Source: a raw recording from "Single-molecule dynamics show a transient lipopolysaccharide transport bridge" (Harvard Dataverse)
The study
The authors image one dye-labelled subunit at a time (LptA, B, C, D or E) of the machine that carries LPS from the inner to the outer membrane. Fast recordings (0.1 s per frame) serve tracking; slower ones (0.5-1.3 s) serve spot lifetimes. Other recordings in the collection involve arabinose induction of LptC variants or an LptC-LptA fusion, or LpxC inhibition, with controls.

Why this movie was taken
It is one of several lifetime recordings of labelled LptC, the inner-membrane-anchored subunit, in untreated bacteria (live Escherichia coli, inferred). Grey shows LptC; tag and dye are unknown. TIRF lights only the cell side next to the coverslip, and cell outlines are not shown. Single panel: 150 frames, 0.50 s apart, 0-74.8 s, the start of a 200 s recording; no stimulus is recorded. The 30.7 µm square is a spot-rich crop at 0.080 µm per pixel, smoothed, background-subtracted, with fixed contrast (brightest objects saturate) and no bleach or drift correction. Spots are diffraction-limited and may vanish by bleaching, blinking or leaving the lit zone; some may be dye on the glass. Brightness and spot counts cannot be compared between movies.

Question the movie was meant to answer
How long do individual LptC spots remain visible in one place in untreated cells?

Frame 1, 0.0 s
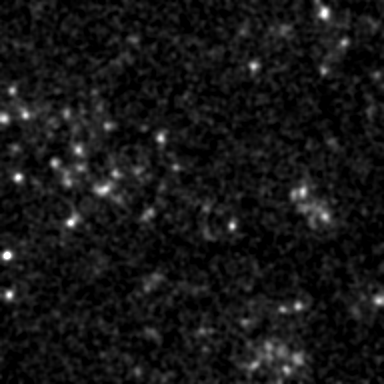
The system is the seven-protein Lpt machine, which moves LPS from the inner to the outer membrane of a Gram-negative cell. From other work, the ABC transporter LptB2FG uses ATP to extract LPS from the inner membrane. LptC, held there by a single transmembrane helix, passes it through its periplasmic β-jellyroll to LptA, and the linked jellyrolls form a bridge to the outer-membrane translocon LptDE. An LptC molecule locked into a bridge should be nearly immobile, because outer-membrane proteins barely move, while unbridged LptC should diffuse in the inner membrane and blur within a 0.5 s frame. How long a spot persists in one place therefore sets a limit on how long LptC stays held, though bleaching, blinking or leaving the lit zone can end it sooner.

At this first moment, with no stimulus, many LptC molecules already appear as compact, separate spots, so some are probably confined. On the right, spots and diffuse signal share an elongated patch about 4 µm long, plausibly one bacterium; other groups spread more widely and may span several cells. The faint haze between spots could be mobile LptC or out-of-focus dye. Isolated bright spots could be bound LptC or dye on the glass. One frame cannot yet show persistence.

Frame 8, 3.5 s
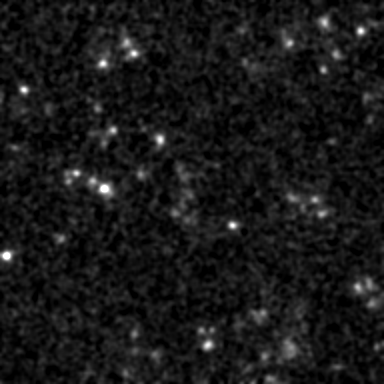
LptC now separates into at least two behaviours: some molecules stay put for seconds, while others move or vanish within a frame or two. Isolated spots near the middle of the field and at the left edge hold position throughout these 3.5 s, as expected for LptC locked into a bridge, although dye stuck to the glass would look the same. In the crowded left group, an elongated blur becomes one compact, brighter spot by 1.0 s and stays there, so a mobile LptC may have been caught, or two molecules may overlap.

Other LptC spots are short-lived: several are steady until 1.0 s and gone by 2.0 s, abruptly enough for bleaching or blinking as well as release. In the elongated patch on the right, signal smears along the presumed cell at 0.5 s, then re-forms as spots in changing places, supporting diffusing LptC. Spots that appear late at upper left could be newly confined LptC, recovery from a dark state, or entry into the lit zone.

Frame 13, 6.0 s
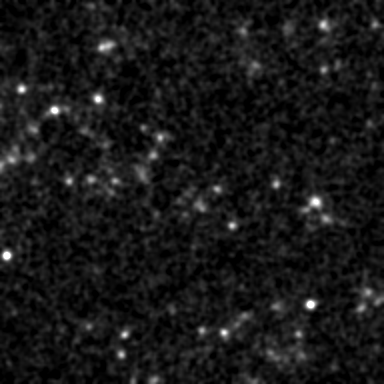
Individual LptC molecules now complete short holds: some stay in place for one to a few seconds and then disappear or disperse, while others have outlasted 6 s. In the crowded left group, the LptC caught at 1.0 s dims at 4.0 s and is gone by 4.5 s, a hold of about 3 s, with only weak signal left around it. That suits LptC returning to diffusion, though bleaching of one dye beside mobile neighbours would look similar.

Near the top left, one LptC stays fixed until 5.0 s while a second spot appears about 1.2 µm away. The first then fades as the second persists, which suggests separate holding sites, though a jump by one molecule cannot be excluded. Two other LptC spots on the left remain nearly in place from 5.5 to 6.0 s, and one in the right-hand patch from 5.0 s, so holds begin as well as end without a stimulus.

The left-edge and central spots still do not move, fitting bridged LptC or dye on the glass.

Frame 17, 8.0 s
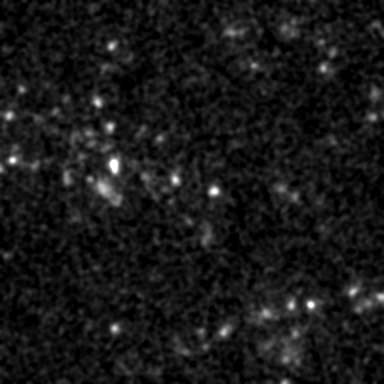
LptC keeps exchanging between mobility and short confinement, and some long-lived spots now end. The left-edge spot loses brightness in several frames, from 7.0 s, to a faint remnant by 8.0 s. A single dye should go dark in one step, so this site probably held more than one molecule, or slipped out of the lit zone. The isolated spot near the middle instead disappears within one frame, between 7.0 and 7.5 s, as bleaching of one dye would do, while another isolated spot beside the left group dims but stays. None visibly travels away, and since dye on glass also bleaches, these losses do not establish bridged LptC.

One LptC on the upper left, compact at 6.0 s, gives way to a weak smear by 6.5 s, which looks more like release into diffusion. The bright right-hand spot holds until 7.5 s, about 2.5 s in place, then only faint signal remains nearby. A lower-right LptC, bright at 6.0 s, stays at its site throughout.

Capture probably continues too. In the left group, a streak about 2 µm long condenses into a bright, slightly elongated spot at 8.0 s, perhaps two LptC molecules close together. Beside it, a 2–3 µm smear fits mobile LptC within one cell. Another LptC near mid-field stays in place through 8.0 s.

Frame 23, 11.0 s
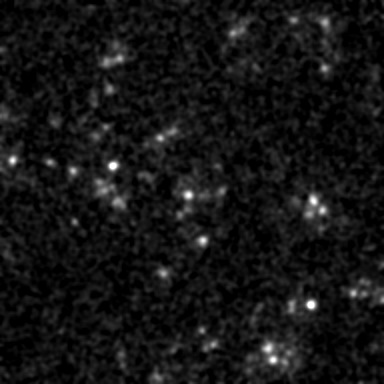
LptC keeps switching between movement and confinement, and the spread of hold times is widening. In the crowded left group, the slightly elongated bright spot stays put for all 3 s and becomes compact around 10.0 s. This fits two close LptC molecules, one of which left or bleached, and the brief dimming at 10.5 s with recovery by 11.0 s suggests blinking or overlap. Beside it, smeared LptC condenses sharply at 10.5 s and spreads again by 11.0 s, too brief to count as stable bridging.

On the right, a streak about 4 µm long at 9.0 s resolves into spots at its two ends by 9.5 s, and by 11.0 s several LptC spots cluster near one end, probably molecules redistributing within one cell.

Lower down, one LptC never moves while its close neighbour brightens in place, holds until 10.5 s and fades. The mid-field spot is largely lost by 8.5 s and an isolated lower-left one by 9.5 s, both without visible travel, so bleaching remains possible.

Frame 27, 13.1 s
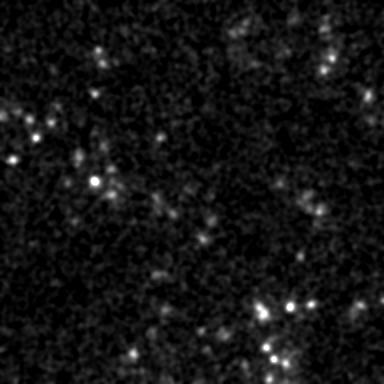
LptC continues to enter and leave confinement, without a stimulus, and some sites light up more than once. In the lower-right group, weak, shifting signal gives way to a compact spot at 12.0 s, which suggests mobile LptC being captured, although arrival in the lit zone would look similar; it is elongated by 13.1 s, probably because a second LptC lies close by. About 2.6 µm away, a spot brightens at 12.6 s at the same site that held LptC until 10.5 s and had only dimmed in between. Blinking, or a second molecule joining one already there, is therefore likelier than a fresh capture. An older neighbour stays in place.

In the crowded left group, the long-held elongated spot loses its brighter part after 12.0 s, ending a stay of about 4 s, while a dimmer spot remains about 0.3 µm away. This supports two LptC molecules held side by side, of which one left or bleached. Another has already appeared nearly 2 µm away at 12.0 s and persists; because both are visible then, a simple jump is unlikely.

Meanwhile, the mid-field and right-hand clusters smear and rearrange, as diffusing LptC would. At the left edge, a different spot from the one that faded earlier has been fixed since about 8 s; it and the lower-right pair are consistent with bridged LptC or adsorbed dye.

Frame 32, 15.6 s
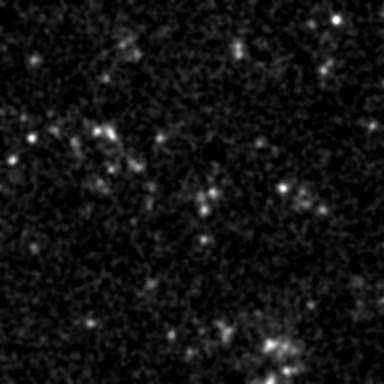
LptC now gives a clear catch-and-release sequence. At the upper left, a pair of weak spots is replaced by one bright, compact spot at 13.6 s, which holds to 14.6 s, when it becomes elongated. By 15.1 s it is gone, and a diffuse patch lies about 1.5 µm away, as expected if LptC left its site and resumed diffusing. Two overlapping molecules, one or both bleaching, could look similar.

Other holds are equally short. The bright spot in the crowded left group dims at 13.6 s and disperses by 14.1 s. In the lower-right group, one LptC stays fixed until 14.1 s and then vanishes abruptly, allowing bleaching, while compact spots below it blur by 13.6 s, which argues against adsorbed dye there. A new hold at the upper right lasts from 14.1 s through 15.6 s.

The left-edge spot and one near mid-field have not moved, so second-scale and longer stays coexist without a stimulus.

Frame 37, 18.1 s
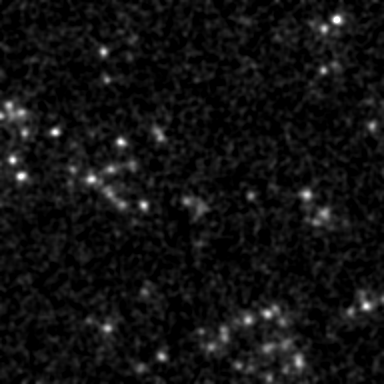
LptC continues to be caught and let go, with new holds of 1 to 2 s starting beside much older ones. In the crowded left group, diffuse signal is replaced at 16.1 s by a bright, compact spot that stays in place through 18.1 s despite varying in brightness, as expected for a mobile LptC captured there. Nearby molecules begin holds of at least 1 to 1.5 s at 16.6 and 17.1 s.

The two mid-field LptC spots are compact at 16.6 and 17.1 s, the lower one in place since about 10.5 s, then both broaden at 17.6 s and leave only weak signal by 18.1 s. The upper-right spot stays sharp, so general defocus is unlikely, and bleaching alone should not broaden a spot. Release into diffusion is possible, but because both change in the same frame, a small movement of their cell could also explain it.

On the right, one LptC is very bright only at 17.1 s, too brief to count as bridging. By contrast, the upper-right LptC has now held for 4 s, and the left-edge spot remains fixed, so bridged LptC or adsorbed dye both remain possible.

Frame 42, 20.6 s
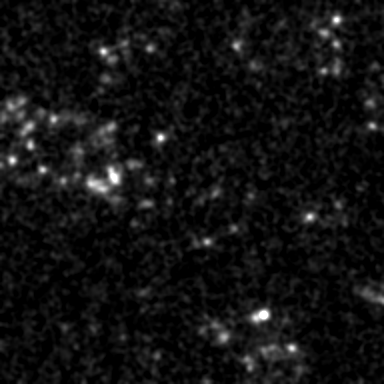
LptC is still cycling between capture and release, and the clearest hold ends in the crowded left group. There, one bright spot, in place since 16.1 s, stays until 20.1 s, about 4 s, then gives way at 20.6 s to an elongated patch beside a newly bright, elongated neighbour. LptC has probably left its site and begun diffusing. The intense, slightly oval spot at 19.1 s suggests more than one molecule, so losing one of an overlapping pair could look similar.

On the right, smeared LptC condenses at 19.6 s, weakens at 20.1 s and is replaced by a compact spot about 2 µm away. That suits one molecule moving between sites, or two separate ones. Near mid-field, the lower spot that had nearly vanished at 18.1 s is back from 18.6 s, about 0.3 µm from its old place. In the lower-right group, a spot blurs at 19.1 s but returns at the same place by 19.6 s. Both returns hint at rebinding, blinking or a brief movement of the cell.

The upper-right LptC has now held for 6.5 s while its close neighbour disperses after 19.6 s. Its continued stay fits a stable bridge, although adsorbed dye remains possible.

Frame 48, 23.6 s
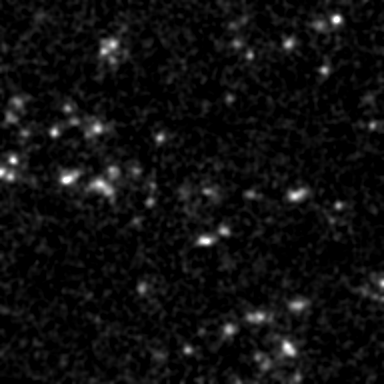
LptC keeps cycling between capture and release, now with a clean, short hold. Near mid-field, a bright, compact spot appears at 22.6 s, stays in place at 23.1 s and gives way to a weak, broader smear by 23.6 s, as expected if a mobile LptC was held for under about 1.5 s and then let go. On the right, a compact spot disperses at 21.1 s and signal wanders as a curved streak before condensing about 2 µm away at 23.6 s, probably release followed by recapture, possibly of a different molecule.

In the lower-right group, one hold ends between 21.6 and 22.1 s. Another LptC appears about 3 µm away at 21.6 s, while the first is still visible, so a simple jump is unlikely; it is gone by 22.6 s. In the crowded left group, the bright elongated signal disperses by 21.6 s, while a nearby LptC is fixed from 22.1 s onward.

The upper-right LptC has now held for 9.5 s, and the left-edge spot also remains, consistent with bridging or adsorbed dye.

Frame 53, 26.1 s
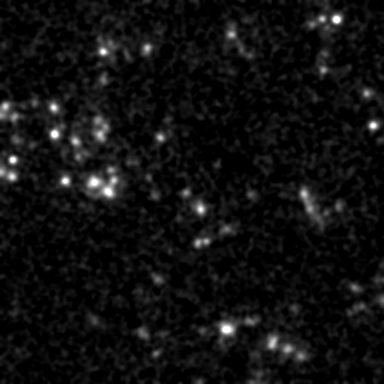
LptC keeps exchanging between motion and confinement. In the crowded left group, LptC condenses into one very bright spot only at 24.1 s, spreads into a streak nearly 2 µm long by 25.1 s, then resolves into separate spots along the same line. Several mobile molecules in one cell, slowing at different places, would do this, though the 24.1 s spot is too brief to be a stable bridge. On the right, LptC disperses by 24.6 s and forms a streak about 3 µm long by 26.1 s, probably diffusion within one cell.

Captures continue near mid-field, where weak signal sharpens at 25.1 s and holds to 26.1 s. To its upper left, an isolated LptC site that has been occupied since the start gains a smear on one side at 25.1 s, while its own signal never drops. A second, mobile molecule passing a held one explains this better than release and recapture. In the lower-right group, one LptC blurs at 24.1 s, then stays put from 24.6 s. The upper-right LptC has now held for 12 s; bridging and adsorbed dye remain unresolved.

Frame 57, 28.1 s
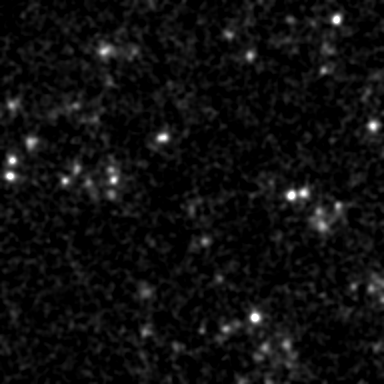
LptC keeps being released and captured, and the crowded left group shows release most clearly. Two bright LptC spots there at 26.1 s weaken at 26.6 s and give way to a thin curved streak at 27.1 s, then faint patches. An immediate neighbour stays compact at its site, so defocus is unlikely and diffusion after release is probable. Higher in this group, another LptC holds from 26.6 to 27.6 s and leaves only a faint smear.

On the right, the streak breaks into shifting patches, then two compact spots about 1 µm apart appear at 28.1 s, too new to count as captured. In the lower-right group, one LptC fades by 27.1 s while another, about 2.4 µm away, holds from 26.6 s onward; both show at 26.6 s, so a simple jump is unlikely. The isolated spot beside the left group brightens and stretches from 27.1 s, probably because a second LptC has stopped next to it.

At the right edge, one LptC flares at 26.1 s, falls back at 26.6 s and flares again by 27.1 s. The low value matches the level it had kept since about 14 s, so one molecule probably stayed while a second blinked or came and went. Such overlaps make single stays hard to time. The upper-right LptC has now held for 14 s.

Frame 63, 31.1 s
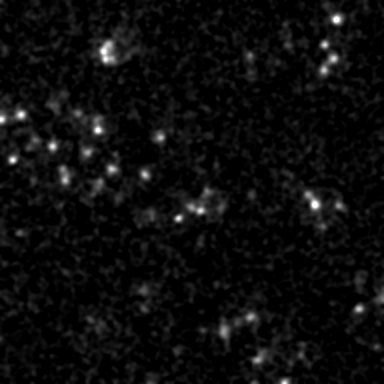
LptC is held at several sites at once in the crowded left group. Two LptC spots appear at separate sites by 29.6 s and stay there through 31.1 s, and a third holds from 30.1 s. An older neighbour remains fixed for all 3 s, so weak mobile signal is probably being captured among already confined molecules. Nearby, another LptC is held at 29.1 to 29.6 s, disperses by 30.1 s and is followed by a spot about 1 µm away at 30.6 s, which suggests release and recapture, or a second molecule.

At the top left, one bright spot becomes a cluster of several LptC spots within about 1.5 µm. The lower of two left-edge spots vanishes by 28.6 s without travel, so bleaching is likely. At the right edge, the LptC held since about 14 s dims and is gone by 30.6 s, after roughly 16 s in place. In the lower-right group, a bright LptC gives way to a streak over 3 µm long at 28.6 s, consistent with diffusion.

The right-hand pair present at 28.1 s weakens within one frame, too brief to be a capture. The upper-right LptC has held for 17 s.

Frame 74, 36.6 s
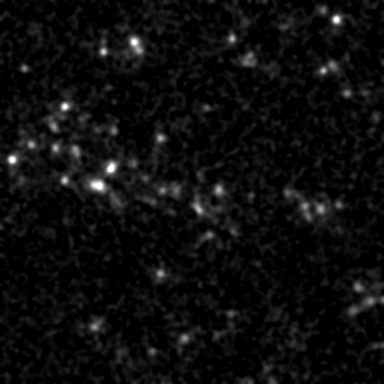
LptC's cluster of holds in the crowded left group proves temporary: the two spots that had appeared by 29.6 s both vanish between 31.1 and 31.6 s, after about 2 s. Two lower neighbours keep their sites through 36.6 s despite varying brightness, so holders of very different persistence sit within about 4 µm. Mobile LptC, meanwhile, forms a streak at 34.1 s, becomes a bright spot with a trailing tail about 2.4 µm away at 34.6 s, and disperses by 35.6 s, too briefly for a stable bridge.

On the right, LptC is held from about 33.1 to 34.6 s, then gives way to a broad patch. A dim neighbour stays compact, so defocus is unlikely and release is probable, although several molecules may overlap there. In the lower-right group, a similar-length hold ends by 35.6 s without a visible smear, leaving bleaching or release possible.

The left-edge spot remains, and the upper-right one has held for 22.5 s, outlasting many neighbouring holds. Bridged LptC or adsorbed dye could explain either.

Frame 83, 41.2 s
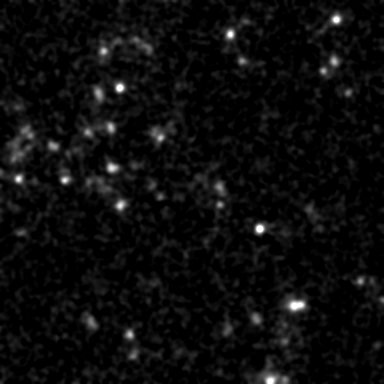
LptC begins several new holds of at least 2 s while one of its longest stays ends. A molecule right of mid-field and another at the upper left appear by 39.2 s and are still in place at 41.2 s, as expected for mobile LptC captured into a bridge. The left-edge LptC, fixed since 8.0 s, drops sharply between 39.2 and 39.7 s, after about 31 s in place, but a dim spot remains at the site. One of two molecules there has probably bleached or left. A spot about 1.6 µm away is already visible at 39.2 s and persists, making a simple jump there unlikely.

In the crowded left group, bright LptC repeatedly alternates between a compact spot and a diffuse patch at nearly the same site. A neighbour stays compact for all 4.6 s, so defocus is unlikely; local release and recapture, or several overlapping molecules, could explain it. The upper-right LptC has held for 27 s, still consistent with bridging or adsorbed dye.

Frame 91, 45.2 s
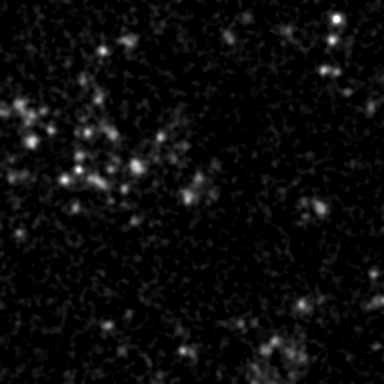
LptC ends both of the holds that were new at 39.2 s, while several molecules stay caught in the crowded left group. The spot right of mid-field vanishes between 41.2 and 41.7 s with no local smear, so bleaching or release could explain it. The upper-left one lasts until 41.7 s and is gone by 42.7 s, putting both stays at roughly 2 to 3 s.

In the left group, two LptC spots keep their sites for all 4 s and a third holds from 42.7 s onward, as expected for bridged molecules. Another, beside one of these, is lost after 43.7 s; a bright spot about 1.7 µm away at 44.7 s then spreads into a streak, probably mobile LptC.

On the right, LptC spreads over about 4 µm at 44.7 s and is compact again by 45.2 s, consistent with diffusion within one cell. In the lower-right group, a fixed spot disappears at 44.7 s and returns in place, so blinking or rebinding may split one stay. The upper-right LptC has held for 31 s, with bridging and adsorbed dye still unresolved.

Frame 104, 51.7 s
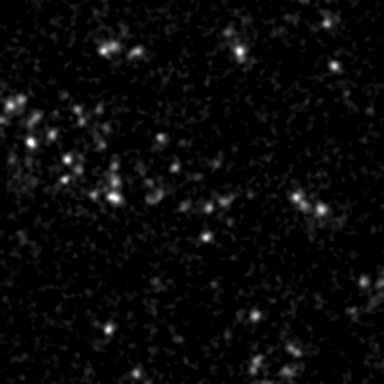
LptC ends several of its long stays here, while other holds continue. The brightest upper-right spot, tracked since 14.1 s, is fixed to 47.2 s, about 33 s. It then fades in steps, dropping at 47.7 s as another spot appears about 1 µm away, and is gone by 49.2 s. Several frames of fading suggest more than one molecule, perhaps with one moving off, although bleaching remains possible. Just below it, a dimmer LptC site occupied since about 10 s goes dark in one frame after 49.7 s, nearly 40 s in all and bleach-like. In the left group, the dim spot beside the early bright pair, present since about 12 s, is lost after 48.2 s.

In and around that group, four LptC spots keep their sites for all 6.5 s, one dimming late, as expected for bridged molecules. Mobile LptC lies among them: three spots in a row at 47.2 s become a smear by 48.2 s, and higher up a bright spot at 49.7 s leaves only a faint curve at 50.7 s.

On the right, a new hold lasts from about 46 to 49 s, then goes dark by 49.7 s; diffuse signal lay beside it throughout, so release and bleaching cannot be separated. Below the left group, LptC weakens around 46.2 s, then holds at nearly its old site from 48.2 through 51.7 s, consistent with blinking or rebinding.

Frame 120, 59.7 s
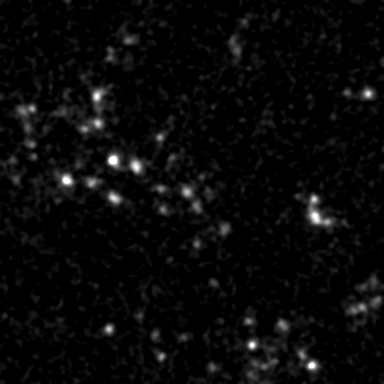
LptC now divides clearly into stable holders and mobile molecules. In the crowded left group, three LptC spots keep essentially their old sites for all 8 s, despite varying brightness, while signal around them is reshuffled between nearly every view. That contrast fits bridged LptC among diffusing copies in the inner membrane, although dye on the glass could also persist. Two other bright spots there fade or vanish by 53.2 s. Higher up, at the top left, a site occupied since 17.1 s fades over about 1.5 s after 55.2 s, ending a stay of about 38 s, so release or bleaching may end long and short stays side by side.

New holds begin in the lower-right group: one LptC appears by 53.2 s and another by 54.7 s, and both remain fixed through 59.7 s. Near the top, LptC does not stay put: between 53.2 and 57.2 s it alternates between a compact spot and a blur over less than 1 µm, then leaves a smear about 2 µm long. That looks like repeated brief confinement of mobile LptC. On the right, paired spots spread, fade and re-form as a bright bent cluster, as several mobile LptC molecules within one cell would.

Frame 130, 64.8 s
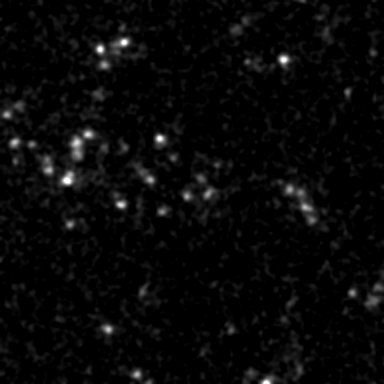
LptC goes on being captured and released around a few lasting holders, and several recent stays end. In the lower-right group, the two LptC spots that were still fixed at 59.7 s are gone by 60.7 and 61.2 s, so their stays lasted roughly 6 and 8 s. Neither leaves a clear smear, leaving release or bleaching open.

In the crowded left group, two bright spots vanish by 60.7 s, while a neighbour holds for all 5 s. About 2 µm from it, LptC alternates between a compact spot and a short smear before dispersing by 63.8 s, suggesting weak or repeated confinement, or overlapping molecules. Nearby, a broad patch at 62.2 s sharpens by 63.3 s and stays in place, probably a mobile LptC just captured. At the top left, LptC is held again from about 61.7 s at nearly the site where a 38 s stay had faded around 56 s, so the site may have recaptured LptC, or a dark dye recovered.

On the right, the bent cluster reduces to one site, held from 60.7 to 63.8 s, then a chain of spots about 3 µm long appears, as several diffusing LptC molecules in one cell could produce. An isolated lower-left spot never moves, fitting bridging or adsorbed dye.

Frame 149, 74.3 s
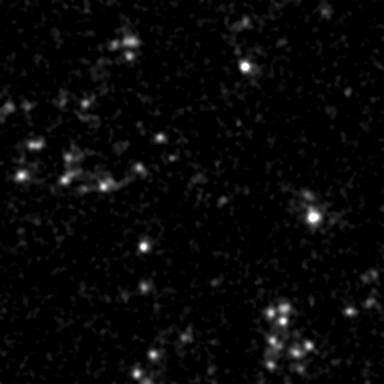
LptC continues to divide between lasting holds and mobility, and one of the cleanest new holds begins just below the crowded left group. There, a compact LptC appears by 67.8 s and stays at its site through 74.3 s, at least 6.5 s. Two left-group LptC spots keep their sites for all 9.5 s, consistent with bridging or adsorbed dye, while a curved, roughly 3 µm streak at 74.3 s fits a molecule diffusing nearby.

Near the top right, two LptC spots about 1.2 µm apart are held by 71.3 s. The upper is gone at 74.3 s while the lower stays sharp, so defocus is unlikely; release or bleaching could explain it. In the lower-right group, diffuse signal at 72.8 s gives way to many compact spots, perhaps LptC slowing or entering the lit zone, but one view cannot show capture.

A lower-left LptC, in place since about 48 s, broadens and shifts sideways by 69.3 s, after some 21 s. Its site then dims, lights again near 72.5 s as one of a pair, and is dark at 74.3 s. This wandering and return favour cell-bound molecules over adsorbed dye alone.

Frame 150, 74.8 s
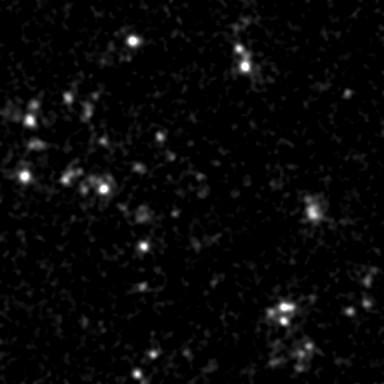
LptC is still both held and mobile when this stretch ends. The molecule just below the crowded left group remains at its site, now for at least 7 s, and two lower-left spots also stay put. In the lower-right group, several LptC spots blur or disperse within 0.5 s while two neighbours stay compact, so defocus is unlikely and most were probably slowing only briefly.

In the left group, the curved streak is gone and the spot at one end is brighter, perhaps mobile LptC being caught. At the top left, a cluster gives way to one bright spot, where LptC had also been compact from about 70.3 to 73.8 s, so this is more likely a return after a one-frame blur than a new capture. Near the top right, a spot reappears above the persistent one, about 1.5 µm away rather than 1.2 µm, so blinking or a different molecule could explain it.

Across these 75 s, untreated LptC spots stay from under 1 s to the whole recording: several sites are occupied for 30–40 s, one left-group site from about 19 s onward, and the isolated site beside that group in every frame. Bright signal also falls by about half, so bleaching cuts many stays short. With blinking, overlap and possible adsorbed dye, these are not direct bridge lifetimes.

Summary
From other work, LptB2FG extracts LPS from the inner membrane and passes it through LptC and LptA to the outer-membrane translocon LptDE; the LptC helix sits between LptF and LptG (PMC9972910). Outer-membrane proteins are nearly fixed and inner-membrane proteins generally diffuse, unless a link between the membranes pins them (PMC5852019). LptC should therefore be nearly immobile when bridged and diffuse when free. Both behaviours appear in these unstimulated cells. Some LptC molecules stay compact for seconds, while others spread into streaks 2–4 µm long, as diffusion within one cell would produce.

Captures and releases probably recur throughout. Signal condenses at 13.6 s, holds for about 1 s and disperses by 15.1 s; near mid-field a hold lasts from 22.6 to 23.1 s and then smears. Longer stays include holds of about 6 and 8 s ending by 61.2 s and one of at least 7 s from 67.8 s. Others last 30–40 s: at the left edge to 39.2 s, at the upper right to 47.2 s, just below it to 49.7 s and at the top left to 55.2 s. One left-group site stays occupied from about 19 s to the end, and one beside that group is occupied in every frame. Bound and mobile LptC still coexist at the end.

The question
The movie answers this partly. Most spots last less than 1 s in one place, many followed ones about 1–8 s, and around ten to fifteen sites stay occupied for more than 20 s. The frames at 13.6–15.1 s and 22.6–23.6 s show short holds best, because signal disperses afterwards. The sequence from 14.1 to 47.2 s shows a long one. The site occupied without a gap from 0.0 to 74.8 s sets no upper limit; it could be bound LptC, successive molecules or dye on the glass. Spots already present at the start or surviving at the end give only minimum times. Bright signal falls by about half over the 75 s, and some long stays end in a single frame, as bleaching would do. Others fade in steps, so more than one molecule can share a site. Bleaching, blinking and overlap prevent reading these as bridge lifetimes, and sites in crowded areas may be refilled, so no reliable average follows.

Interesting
First, LptC stays may fall into several classes: sub-second pauses, holds of seconds, and sites occupied for tens of seconds. Pauses could be LptC slowed within LptB2FG, which may still drift in the inner membrane, and longer holds complete bridges. Confidence in the spread is high, in separate classes low. Fitting bleach-corrected lifetimes at several laser powers and frame intervals, with bridge-defective LptC and fixed-cell controls, would test this.

Second, some sites seem to be reused. A lower-right spot returns in place at 45.2 s, one below the left group recovers by 48.2 s, and the top-left site, faded around 56 s, is occupied again from 61.7 s. A stable translocon could recapture LptC, but blinking is equally plausible. Confidence is low; imaging LptD in a second colour and measuring dye blinking would help.

Third, the right-hand patch still yields spots and smears within the same few micrometres at 74.8 s. One cell may redistribute a mobile LptC reserve, perhaps refilled from outside the lit zone. Confidence is moderate; outlining cells and bleaching the lit side would test replenishment.

